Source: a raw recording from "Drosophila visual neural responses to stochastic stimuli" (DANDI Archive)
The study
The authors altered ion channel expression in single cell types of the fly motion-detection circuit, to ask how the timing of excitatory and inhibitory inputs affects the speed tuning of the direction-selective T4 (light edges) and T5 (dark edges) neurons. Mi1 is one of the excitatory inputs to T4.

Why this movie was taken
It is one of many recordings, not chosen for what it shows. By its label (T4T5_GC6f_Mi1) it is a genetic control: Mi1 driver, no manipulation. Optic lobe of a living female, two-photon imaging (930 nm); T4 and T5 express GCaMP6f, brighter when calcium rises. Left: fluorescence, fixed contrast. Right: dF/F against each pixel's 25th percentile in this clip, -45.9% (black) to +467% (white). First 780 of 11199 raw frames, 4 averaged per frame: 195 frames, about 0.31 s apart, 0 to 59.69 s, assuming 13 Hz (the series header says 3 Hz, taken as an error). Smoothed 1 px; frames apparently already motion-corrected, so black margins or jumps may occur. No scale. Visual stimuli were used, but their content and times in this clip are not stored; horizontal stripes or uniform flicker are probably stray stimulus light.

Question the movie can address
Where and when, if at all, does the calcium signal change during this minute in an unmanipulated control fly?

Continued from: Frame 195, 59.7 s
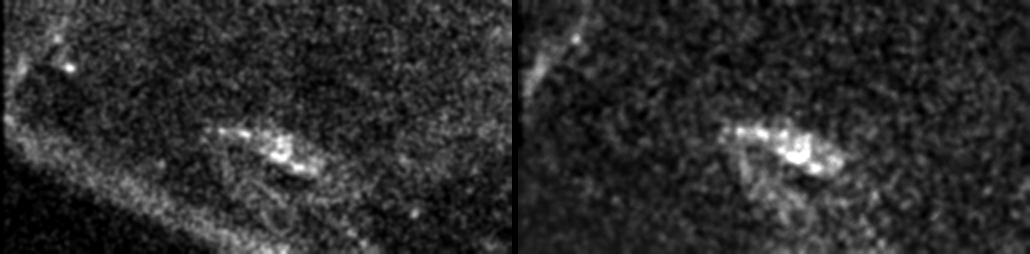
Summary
T4 and T5 neurons turn well-timed excitatory and inhibitory inputs into direction-selective calcium signals, which their axons carry to the lobula plate. Here their GCaMP6f showed a mostly quiet circuit interrupted by about six local responses. The first and strongest began weakly at one end of the dense band (8.9 s). It then swept through presumed terminals (10.8 to 13.2 s) while a peak travelled along the band the same way (12.0 to 12.9 s); the band cleared by about 16.3 s. The second (22.8 to 25.5 s) repeated the terminal sweep, more weakly, with the band almost silent. The third (32.6 to 36.0 s) ran the opposite way in both terminals and band, on a neighbouring terminal track. A small fixed response followed (36.6 to 38.5 s). The fifth (45.5 to 48.3 s) repeated the third's direction with the band beside it quiet. The sixth (from 56.6 s) replayed the first, in the same direction, about 48 s later, and was still active at 59.7 s. Each involved only part of the tissue, as expected if neurons with small receptive fields are driven in turn.

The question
Calcium clearly changes, at repeated times and in ordered places. Rest at 0.0 and 29.2 s contrasts with band and terminals active together at 12.3 s, paired strands and a terminal cluster at 34.8 s, and a granular terminal arc at 59.7 s. Signals occur in the band, thin neurites and terminal-like patches, and many last under a second at one site. Absolute times depend on the assumed 13 Hz. Brief or weak events could be missed, and small focus changes may sharpen some declines. Layer identity, T4 versus T5, and the stimulus itself remain unknown. One control fly cannot show what Mi1 contributes.

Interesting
First, the activity is probably driven by the stimulus. The main responses began about 12 s apart (near 10, 22, 33, 46 and 57 s), and the first pattern returned after 48 s. In three other control flies of this dataset the total response rose and fell with best alignment to this fly at zero time shift. Confidence is high; aligning recordings to stimulus times would settle it.

Second, sweeps one and two share one terminal track and direction, and three and five share a neighbouring track in the opposite direction. This fits adjacent lobula plate layers with opposite preferred directions, known from other work (PMC5582866), each responding to an edge moving its way. The tracks are clear, the layer identity only likely; edges of known direction with a neuropil marker would test it.

Third, the band travelled with the terminals in the first and third sweeps but hardly responded along its length in the second and fifth. One guess is that it holds the dendrites of T4 or T5 only, and that light and dark edges alternated. Weaker stimuli, or dendrites outside the plane, could also explain this; separate T4 and T5 drivers would distinguish these.

